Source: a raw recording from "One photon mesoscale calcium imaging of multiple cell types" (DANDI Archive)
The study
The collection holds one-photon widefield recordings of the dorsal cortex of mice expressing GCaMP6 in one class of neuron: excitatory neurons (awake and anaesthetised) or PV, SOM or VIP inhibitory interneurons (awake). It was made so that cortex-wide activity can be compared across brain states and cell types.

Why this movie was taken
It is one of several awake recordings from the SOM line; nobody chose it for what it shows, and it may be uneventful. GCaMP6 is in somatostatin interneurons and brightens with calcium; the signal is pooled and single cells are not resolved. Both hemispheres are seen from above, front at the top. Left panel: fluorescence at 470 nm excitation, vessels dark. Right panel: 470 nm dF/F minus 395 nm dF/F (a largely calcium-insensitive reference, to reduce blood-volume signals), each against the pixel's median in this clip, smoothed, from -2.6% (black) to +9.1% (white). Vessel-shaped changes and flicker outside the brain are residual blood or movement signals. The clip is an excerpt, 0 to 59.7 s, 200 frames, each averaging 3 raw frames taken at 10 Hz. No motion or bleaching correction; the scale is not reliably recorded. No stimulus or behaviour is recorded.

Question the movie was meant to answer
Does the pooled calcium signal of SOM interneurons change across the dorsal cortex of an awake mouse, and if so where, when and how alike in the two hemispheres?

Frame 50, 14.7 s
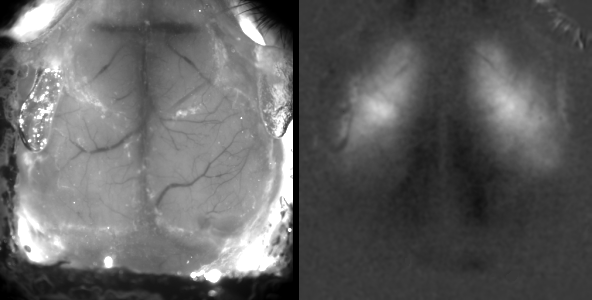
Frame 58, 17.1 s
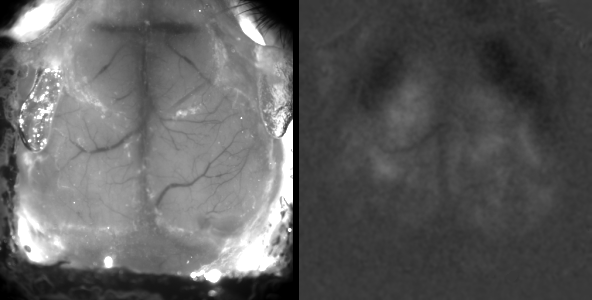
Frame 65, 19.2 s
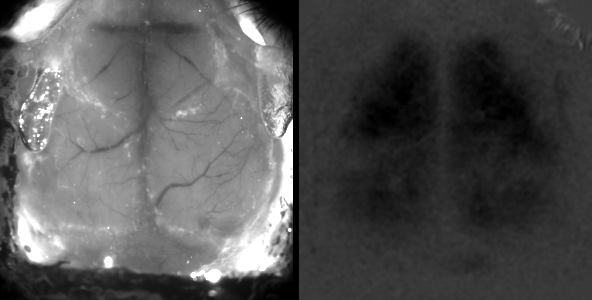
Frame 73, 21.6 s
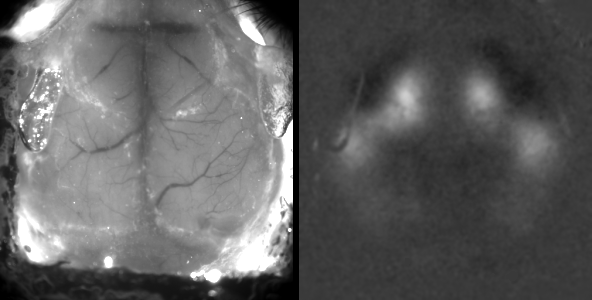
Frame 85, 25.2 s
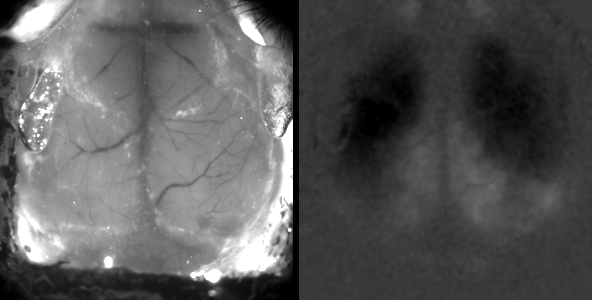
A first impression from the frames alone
Anterolateral SOM trough accompanies or follows each strong medial posterior activation and can outlast it. Anterolateral calcium falls far below its median around or within about a second of medial posterior peaks (12.6, 25.2, 36.6, 40.8-42.6, 45.9, 56.1, 59.4-59.7 s). At 42.6 and 59.7 s the trough holds or deepens while the posterior signal is fading or gone, so it is not a mirror image of posterior brightness. The notes report that it is present in the 470 nm fluorescence. SOM cells are known targets of VIP inhibition. It is inference that a movement- or arousal-linked VIP volley silences anterolateral SOM cells while posterior SOM cells are driven. Loss of pyramidal drive is the simpler alternative.

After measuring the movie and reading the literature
Front-side SOM signal drops as midline-rear rises
In one awake mouse, all 18 brief rises of SOM-cell calcium at the rear midline of the cortex came with a fall at the front sides, often alongside a twitch-like flicker at the edge of the view; a second SOM mouse shows a similar fall, a third does not, and the cause is untested.

First, what could not be run: no GFP control, excitatory or PV movie, behaviour record or VIP silencing was available, so cause and mechanism are untested. One test went against a neural reading: regressing out the inferred 395 nm trace with lags from past to future removes the effect.

In SOM11, when pooled SOM calcium rises along the posterior midline, anterolateral SOM calcium falls in both hemispheres. In a fixed-window test this holds for 18 of 18 posterior peaks, against 8.7 by chance, and equally in 470 nm fluorescence alone. High-passed correlation is about -0.57 at 0.3-0.6 s. Control patches stay nearly flat and image shift is under 0.03 px.

Two parts of the claim weaken. The deepening at 42.6 s comes largely from the subtracted reference; 470 nm is lowest at 41.1 s. And the depth is not distinctive: minima reach the lowest quartile in 72% of events against 57% by chance, from a median baseline of an upward-skewed signal. The event is better called a fall toward a floor (inference).

Could processing have made it? Reference subtraction did not, since 470 nm shows it; median baseline cannot set timing; no global signal was removed that would impose opposite signs. Averaging three raw frames limits timing to 0.3 s, and the excerpt is 600 of 2089 raw frames.

In SOM11 the events go with flicker in the whisker corner: anterolateral signal falls in 13 of 14 bursts and posterior rises in 12 of 14. That this is a twitch is inference; no behaviour is recorded.

Generality is mixed. SOM09 repeats the fall in 13 of 15 events (p = 0.006), yet its continuous correlation is positive and its movement test null; SOM15 gives 8 of 11 (p = 0.11). VIP mice give 10 of 19, 3 of 7 and 9 of 12.

The VIP volley is neither shown nor excluded. VIP signal does not rise after bursts, but it is high during VIP15's main bout and peaks just before bursts in VIP13. A loss of shared drive is somewhat better supported by whisker motor cortex, where layer 2/3 cells hyperpolarise and fire less at whisking onset (PMC5196025). Blood volume remains open: zero-lag and past-lag regressions keep the coupling, future lags remove it, and 470 nm leads 395 nm by about 0.9 s, so that regression may remove neural signal.

No parent paper was found. What is left as new is a region-opposed SOM event, counted in two mice.

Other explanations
1. VIP volley silences anterolateral SOM cells (first reader). About 20%. Cannot be tested across separate mice. For: VIP-to-SOM inhibition is established; anterolateral VIP signal is high (to about +6%) during VIP15's one strong movement bout at 15-19 s and peaks near +0.5% about 0.6 s before bursts in VIP13. Against: no VIP rise follows bursts: VIP15 -0.92 (p = 0.03), VIP13 -0.42 (p = 0.047; 470 nm -0.15, p = 0.31), VIP06 +0.09 (p = 0.63). I give the VIP15 fall little weight: 4 of its 5 bursts belong to that one bout, so it partly measures the bout ending.

2. Haemodynamic or reference artefact. About 25%. For: inferred 395 nm dips about 0.3% in both regions at bursts, then rises about 0.35%; regression with lags -0.9 to +0.9 s abolishes the coupling (minimum r -0.10 to -0.12, p about 0.4), and future-only lags nearly do (-0.13, p = 0.27). Against: zero-lag regression leaves -0.46 to -0.53 and past-only lags -0.44; 470 nm leads 395 nm by about 0.9 s (r = -0.69), so future 395 nm may carry the consequence of the neural signal; the 470 nm swing exceeds 2%. Not excluded without GFP.

3. Frame movement or focus, about 5%: shifts below 0.03 px, quiet patches, though slow shift correlates with AL (r about +/-0.74), possibly because brightness change biases that estimate.

4. Coincidence of independent rhythms, about 5%: 0 of 171 shifts in SOM11 and p = 0.006 in SOM09, but one minute per animal.

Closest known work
Nearest: PMC5196025 (opened by passages). At spontaneous whisking onset, layer 2/3 cells of whisker motor cortex hyperpolarise and fire less while layer 5 rises. Same: frontal decrease at movement onset. Differs: electrophysiology at one site, not SOM-specific. Left as new: the opposite-signed posterior-midline and anterolateral changes in pooled SOM calcium.

PMC8285666 (opened by passages): widefield and firing show a transient reduction of orofacial sensorimotor cortex beside excitation elsewhere. Differs: trained, whisker-cued task, not SOM cells.

PMC5946730 (opened by passages): V1 Sst cells weakly suppressed by locomotion in darkness, raised with a grey screen. Differs: one area, two-photon.

PMC5030095 (opened by passages): in darkness V1 SST cells largely unresponsive to locomotion while VIP respond. Differs: one area, no seesaw.

PMC13326863 (opened by passages): spontaneous whisker and body twitches mark brief arousal changes. Differs: auditory cortex excitatory cells.

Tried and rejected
First-draft '17 of 18' compared maximum before with minimum after, which is biased toward a fall; replaced by the fixed-window test. First-draft use of VIP15 as evidence against VIP was downgraded: its bursts are mostly one bout. Raw AL-MP correlation in other mice was dominated by slow common changes, so traces were high-passed. Rigid-shift speed proxy: null in SOM11 (AL p = 0.35, MP p = 0.14). Movement proxies in SOM09 (noisy) and SOM15 (sustained) are weak nulls. MP peaks without detected movement: only 3, AL also fell, too few. Lagged 395 nm regression removes the effect and is kept as an unresolved result against. P values are not corrected for the many tests.

